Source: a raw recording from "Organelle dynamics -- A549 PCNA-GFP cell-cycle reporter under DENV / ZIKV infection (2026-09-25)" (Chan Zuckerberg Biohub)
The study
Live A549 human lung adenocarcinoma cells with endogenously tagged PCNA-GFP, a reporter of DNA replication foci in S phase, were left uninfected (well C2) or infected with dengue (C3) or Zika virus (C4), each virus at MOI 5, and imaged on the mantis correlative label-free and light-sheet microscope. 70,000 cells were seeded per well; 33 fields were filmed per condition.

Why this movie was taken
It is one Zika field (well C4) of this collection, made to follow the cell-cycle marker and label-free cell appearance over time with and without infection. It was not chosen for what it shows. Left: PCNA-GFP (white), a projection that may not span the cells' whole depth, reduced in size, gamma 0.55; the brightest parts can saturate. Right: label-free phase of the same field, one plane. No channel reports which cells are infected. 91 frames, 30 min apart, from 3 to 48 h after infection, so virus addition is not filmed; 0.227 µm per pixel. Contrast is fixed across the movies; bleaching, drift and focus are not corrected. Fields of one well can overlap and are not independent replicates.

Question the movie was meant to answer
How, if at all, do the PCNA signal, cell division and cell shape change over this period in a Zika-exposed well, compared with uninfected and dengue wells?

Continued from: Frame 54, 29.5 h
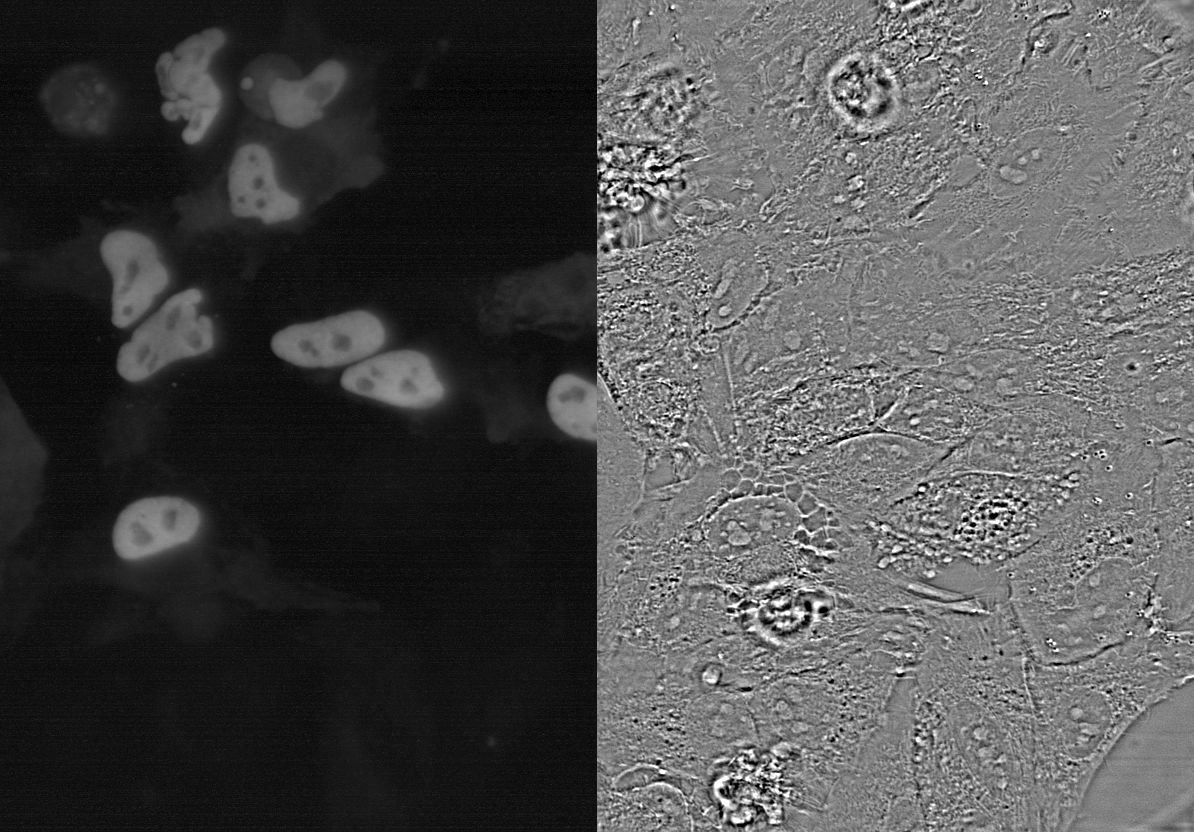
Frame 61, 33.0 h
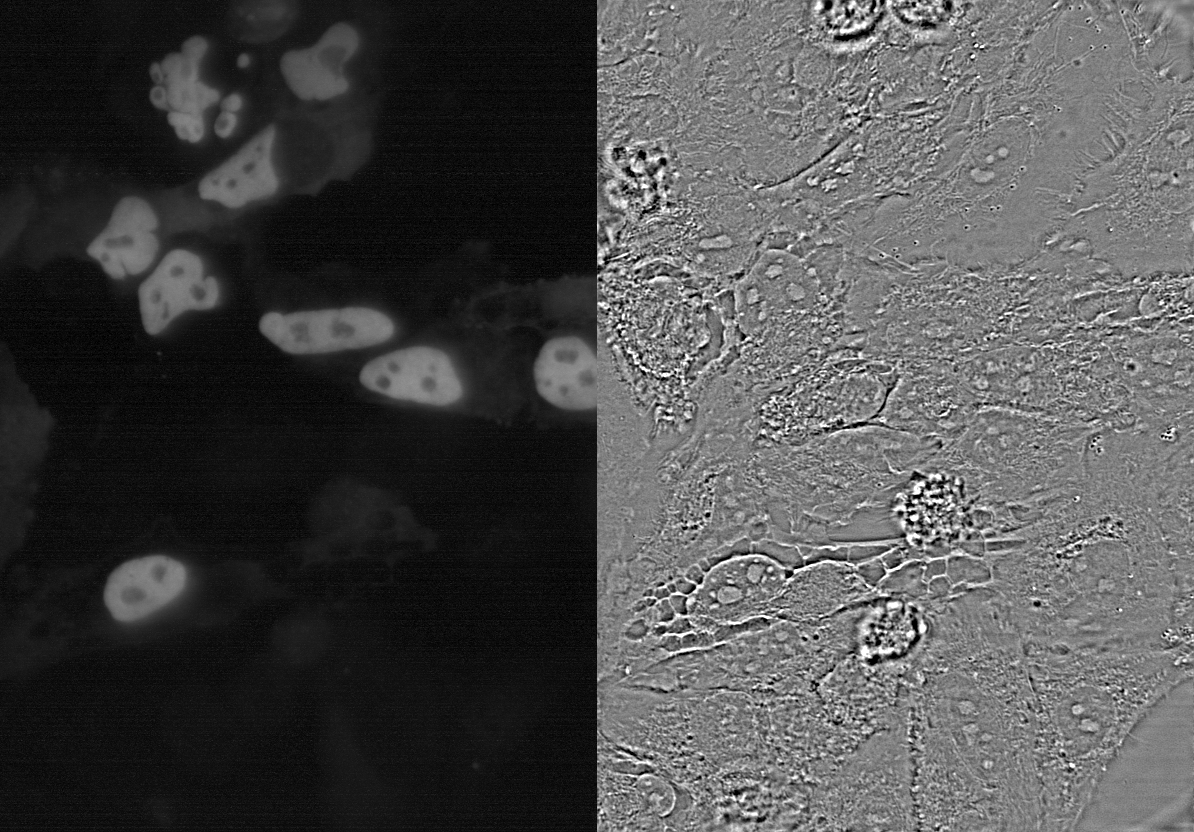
Vacuolation spreads through one affected cell while it stays alive. By 33.0 h its honeycomb surrounds much of the nucleus and runs along a long process, yet its PCNA remains nuclear and smooth, so this is still not apoptotic collapse. At the left edge, large crescent-shaped clear spaces appear around a poorly tagged granular cell from 31.0 h, but they open, move and close between frames. They could be vacuoles, or gaps where it overlaps its tagged neighbour, so they add little support for Zika-driven ER vacuolation.

Death continues among poorly tagged cells. At the top edge one becomes a bleb cluster at 31.0 h and a refractile body beside the older corpse by 33.0 h. The vesicle-packed cell above the long process contracts into blebs at 32.5 h and a compact ball by 33.0 h, probably dying, though mitosis cannot yet be excluded. The left-edge bleb cluster remains condensed, favouring death. Below, a poorly tagged cell rounds at 32.0 h, forms paired bodies at 32.5 h and flattens by 33.0 h, probably dividing.

The uppermost lobed nucleus splits into separate PCNA-bearing bodies without cell rounding, suggesting micronucleus-like fragmentation or early death. Other tagged nuclei still lack replication foci 14–17 h after division: prolonged G1 or arrest, with no demonstrated viral cause.

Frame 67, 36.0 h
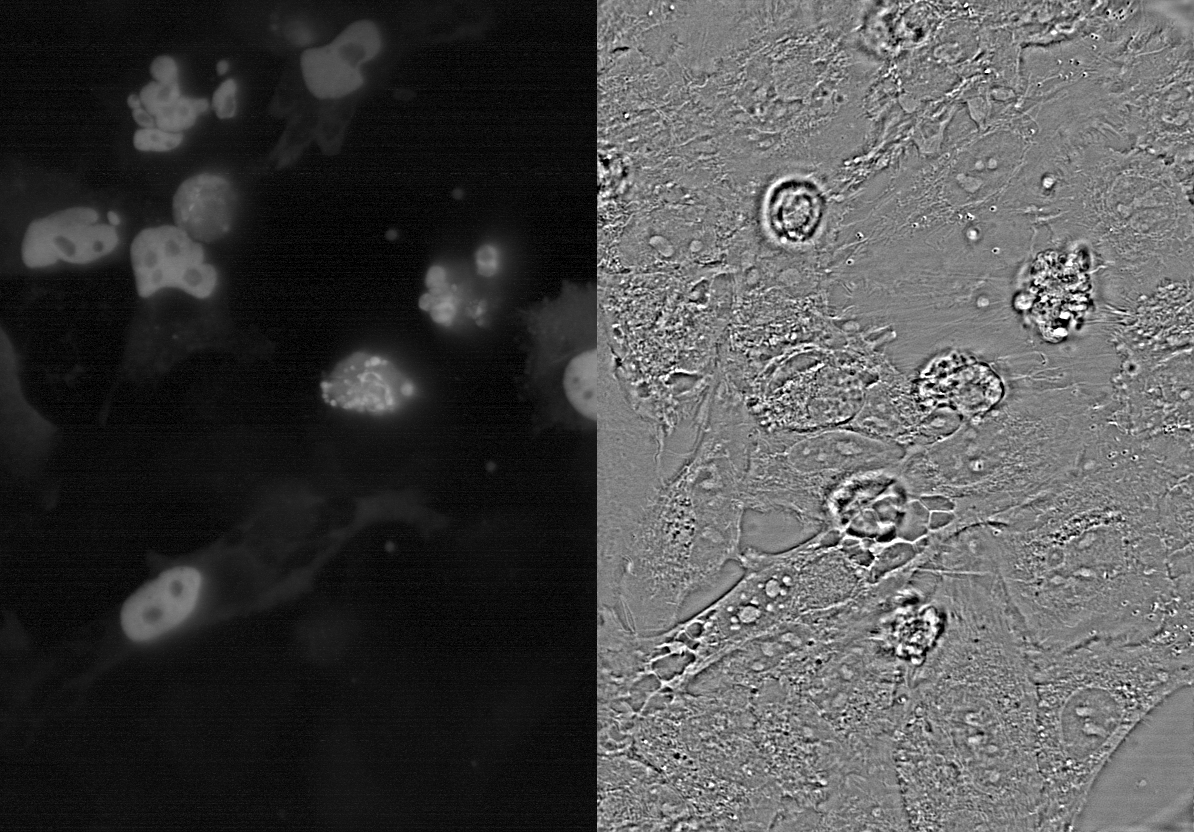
Death accelerates: three tagged cells collapse within three hours. The one below the uppermost lobed nucleus goes first, its smooth nucleus breaking into PCNA-bright clumps by 33.5 h, then becoming a speckled round body and a refractile sphere by 36.0 h. The lower right-centre nucleus is intact at 34.5 h, crumpled at 35.0 h and scattered specks at 35.5 h. Its elongated neighbour follows by 36.0 h, probably becoming the fragmented body to its right, beside a vacuolated process that has pulled back toward the edge. Nuclear shrinkage and fragmentation fit apoptosis, not S-phase foci; Zika-induced death is plausible but unproven.

Division probably still continues: a poorly tagged cell at the upper right edge is round on retraction fibres at 35.0 h and flat again by 35.5 h.

The balled, vesicle-packed cell has not respread, so death is now favoured over mitosis. The honeycombed cell beside it narrows but keeps smooth nuclear PCNA, so vacuolation has not killed it quickly. The uppermost fragmented nucleus also persists, weakening early death as its explanation.

Surviving tagged nuclei show no clear replication foci, consistent with prolonged G1 or arrest.

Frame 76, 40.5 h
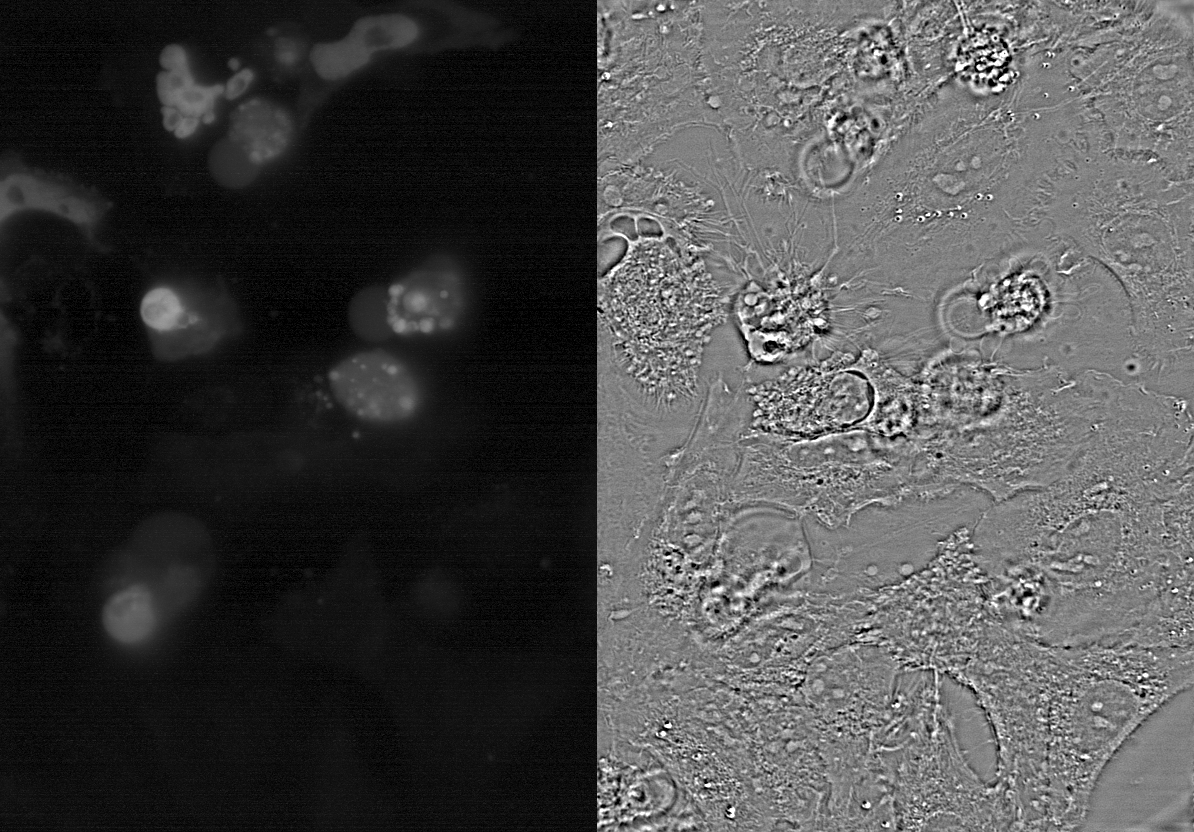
The honeycombed cell dies about 9.5 h after its vacuoles first appeared. Its nucleus is still smooth at 37.0 h, some 22 h after its division. By 37.5 h the cell has collapsed into blebs and the nucleus has shrunk to a compact bright mass, with PCNA already in the body. The body swells by 38.5 h; a small blister excludes PCNA until about 39.5 h, and a large one holds it by 40.5 h. Shrinkage without scattered fragments, followed by swelling, fits vacuolation ending in paraptosis-like or necrotic death, but apoptosis with late membrane failure remains possible.

The notched left-centre nucleus is intact at 39.0 h and by 40.0 h is a dense ball with small fragments in a contracted, fibre-tethered cell, more like apoptosis. At the left edge, the granular poorly tagged cell rounds within its clear spaces at 39.0 h and flattens by 40.0 h, while the tagged nucleus bent around it dims against its cytoplasm by 40.5 h, perhaps from envelope leakage. Older corpses blister, consistent with secondary necrosis. At the top edge a poorly tagged cell becomes a bleb cluster at 40.5 h, probably another death.

A poorly tagged lower cell rounds at 38.5 h, is a faintly PCNA-positive pair at 39.0 h and respreads by 40.0 h, so division probably continues. Zika's role remains plausible but unproven.

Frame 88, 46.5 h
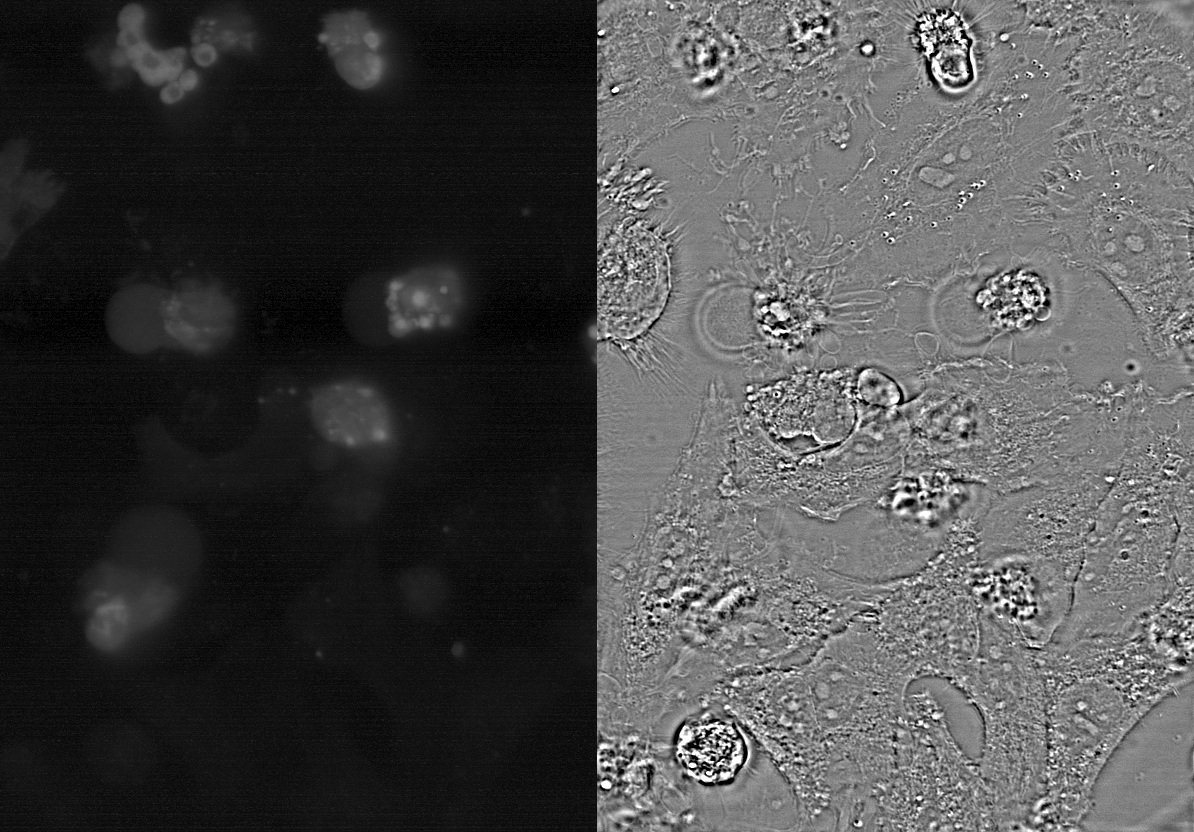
Death now removes almost every strongly tagged cell still in view, while poorly tagged cells keep much of the sheet. The left-centre corpse's compact PCNA mass disperses by 41.5 h into its body and a large new blister, which persist to 46.5 h. The honeycombed cell's corpse also loses its compact nuclear mass by 41.5 h, leaving specks between PCNA-filled blisters. Such release suggests that nuclear boundaries failed as both corpses passed into secondary necrosis. The tapered cell at the top still has a thin process at 45.5 h; by 46.0 h it is a blebbed body whose PCNA is gathered in unequal bright clumps, and it stays so at 46.5 h. Death is likely, but it is too soon to exclude mitosis.

A poorly tagged lower-left cell blebs at 42.0 h, is compact by 43.0 h and never respreads, favouring death. Two other poorly tagged cells probably divide. One at the lower edge is round on retraction fibres at 43.0 h and beaded and flattening at 43.5 h. The other, at the lower right, is a smooth, fibre-anchored sphere at 43.5 h, two bodies at 44.0 h and flat by 44.5 h.

With so few intact tagged nuclei left, the absence of replication foci can no longer establish G1 arrest. Zika killing remains plausible but unproven.

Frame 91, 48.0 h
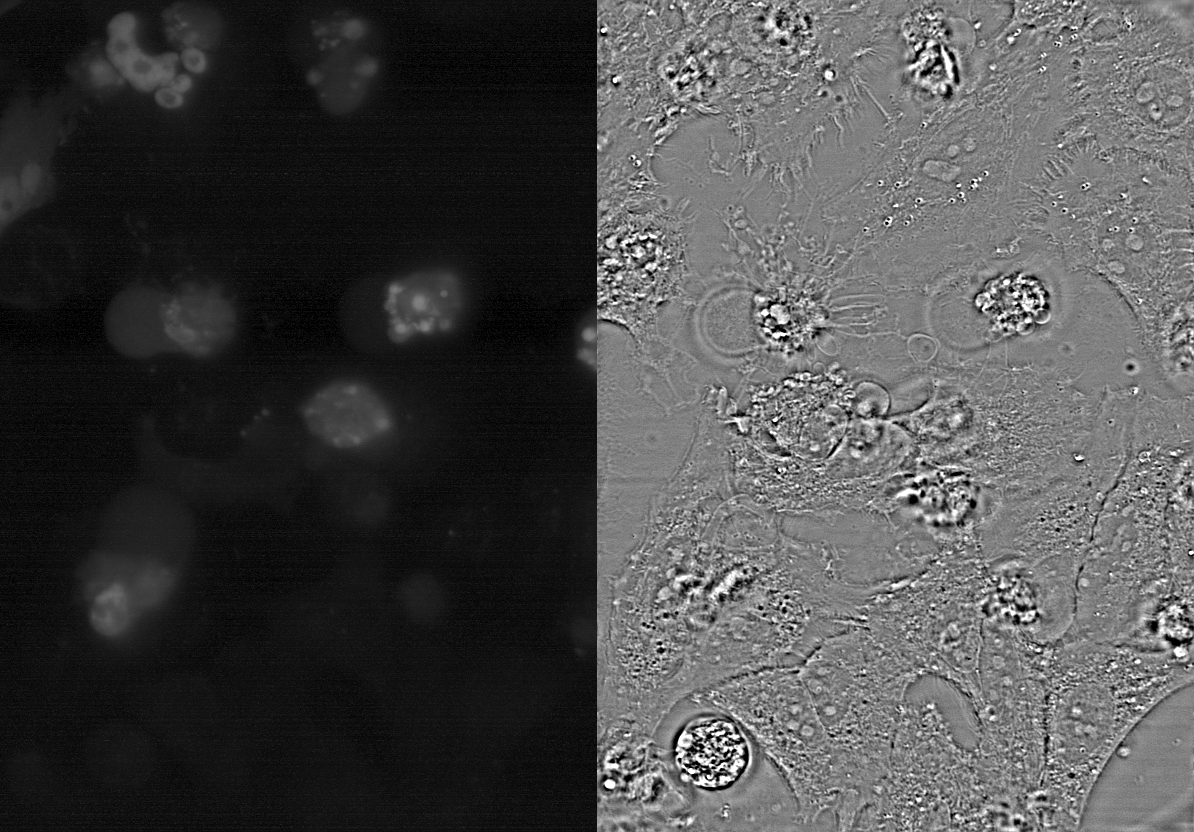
The tapered cell at the top is dying, and that settles the choice left open at 46.5 h. Its PCNA stays in unequal clumps through 47.0 h. By 47.5 h the signal falls to about half, leaving patches and specks in a diffuse body, and by 48.0 h it is dimmer still, having neither split evenly nor respread. That fits apoptotic fragmentation followed by PCNA leaking from the corpse better than mitosis.

At the left edge, a rounded, nearly PCNA-negative cell loses its smooth boundary by 47.0 h and compacts into granules. Death is probable, but 1.5 h is too short to be sure. Just above it, a tagged cell moves further into view with a notched nucleus and considerable cytoplasmic PCNA. It is probably the cell with the bent nucleus that slid to this edge after 40.5 h, so envelope leakage is at least as likely as recent mitosis, and some tagged cells survive. The fragmented uppermost nucleus also keeps its compact PCNA bodies.

Older corpses barely change, while flat, poorly tagged cells persist. Active early cycling gave way to widespread death, but attributing this to Zika requires the control wells and an infection marker.

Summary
PCNA clamps load onto replicating DNA as foci, unload at S-phase end, and mix with cytoplasm when the nuclear envelope opens at mitosis. Until 18.5 h these A549 cells cycled: foci became coarser through late S and vanished between about 11 and 13.5 h. At 14.0 h most tagged nuclei were smooth around dark nucleoli, consistent with G2, while one cell was already mitotic. G2 lasted roughly 2–4 h in the cells followed, and their daughters rebuilt PCNA-filled nuclei by 18.5 h.

The daughters then showed no clear replication foci, and many nuclei were lobed or budded by 22.0 h. Probable apoptosis began at 20.5 h, and further deaths followed in tagged and poorly tagged cells. One lobed nucleus lost its PCNA contrast at 22–24 h while its cell stayed flat. One tagged cell developed honeycomb vacuoles from 28.0 h and collapsed by 37.5 h, still without foci about 22 h after its division. Deaths clustered at 33–36 h and continued to 48.0 h, leaving mainly PCNA-speckled or blistered corpses among the tagged cells, while many flat, poorly tagged cells persisted.

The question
This movie answers the question partly. PCNA changes from S-phase foci (5.5–12.5 h) to smooth nuclear signal, then to clumps or diffuse signal in dying cells (20.5–48.0 h). Tagged cells divide at 8–18.5 h; later probable divisions involve poorly tagged cells, the last at 43.5–44.5 h. Cells become vacuolated (from 28.0 h) or collapse into blebbed bodies (from 20.5 h).

Other fields give context. In three uninfected fields, most tagged daughters followed formed replication foci about 5–11 h after division, though one took about 18 h, and tagged cells were still cycling late in the movie. Here the intact tagged daughters stayed smooth for as long as they could be followed, up to about 22 h. In a second Zika field, early-born daughters did enter S phase, so there is no uniform block; in one dengue field a pair born by 18 h showed no foci at 28 h. In both of those fields nearly all strongly tagged cells seen had collapsed by 38 h. Late death and failure to re-enter S phase therefore go with virus exposure, and dengue looks similar to Zika, but there is one well per condition, few cells and no infection marker, so neither can be assigned to Zika in any given cell.

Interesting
1. Smooth oval nuclei gave rise, after division, to several lobed daughters (22.0 h). One lobed cell died by 25.5 h, while the uppermost fragmented nucleus persisted to 48.0 h. Lobed daughters also arise in an uninfected field, where they still form replication foci, so lobing alone is not a Zika effect. Mitotic error, weak lamina or perinuclear viral compartments could cause it. Lineage tracking with histone, lamin and Zika NS3 or dsRNA labels would test whether lobing is more common in infected cells.

2. Honeycomb vacuoles preceded death by about 9.5 h, and the nucleus shrank without scattering before the body swelled and a blister filled with PCNA. ER-derived vacuoles and paraptosis-like death are described in Zika-infected HeLa cells, fibroblasts and astrocytes (reviewed in PMC9555206). My confidence is low to moderate from one well-followed cell. ER and endosome markers, a caspase reporter, a membrane-permeability dye and caspase inhibition would separate the routes.

3. Strongly tagged cells seemed to die more often than poorly tagged ones. Clonal susceptibility, tagging effects or easier detection could explain this. Light damage alone is less likely, because strongly tagged uninfected cells imaged the same way kept dividing, but light could add to virus. Confidence is low. Counting deaths by initial PCNA-GFP level in all three wells, with unilluminated fields and endpoint viral staining, would test it.

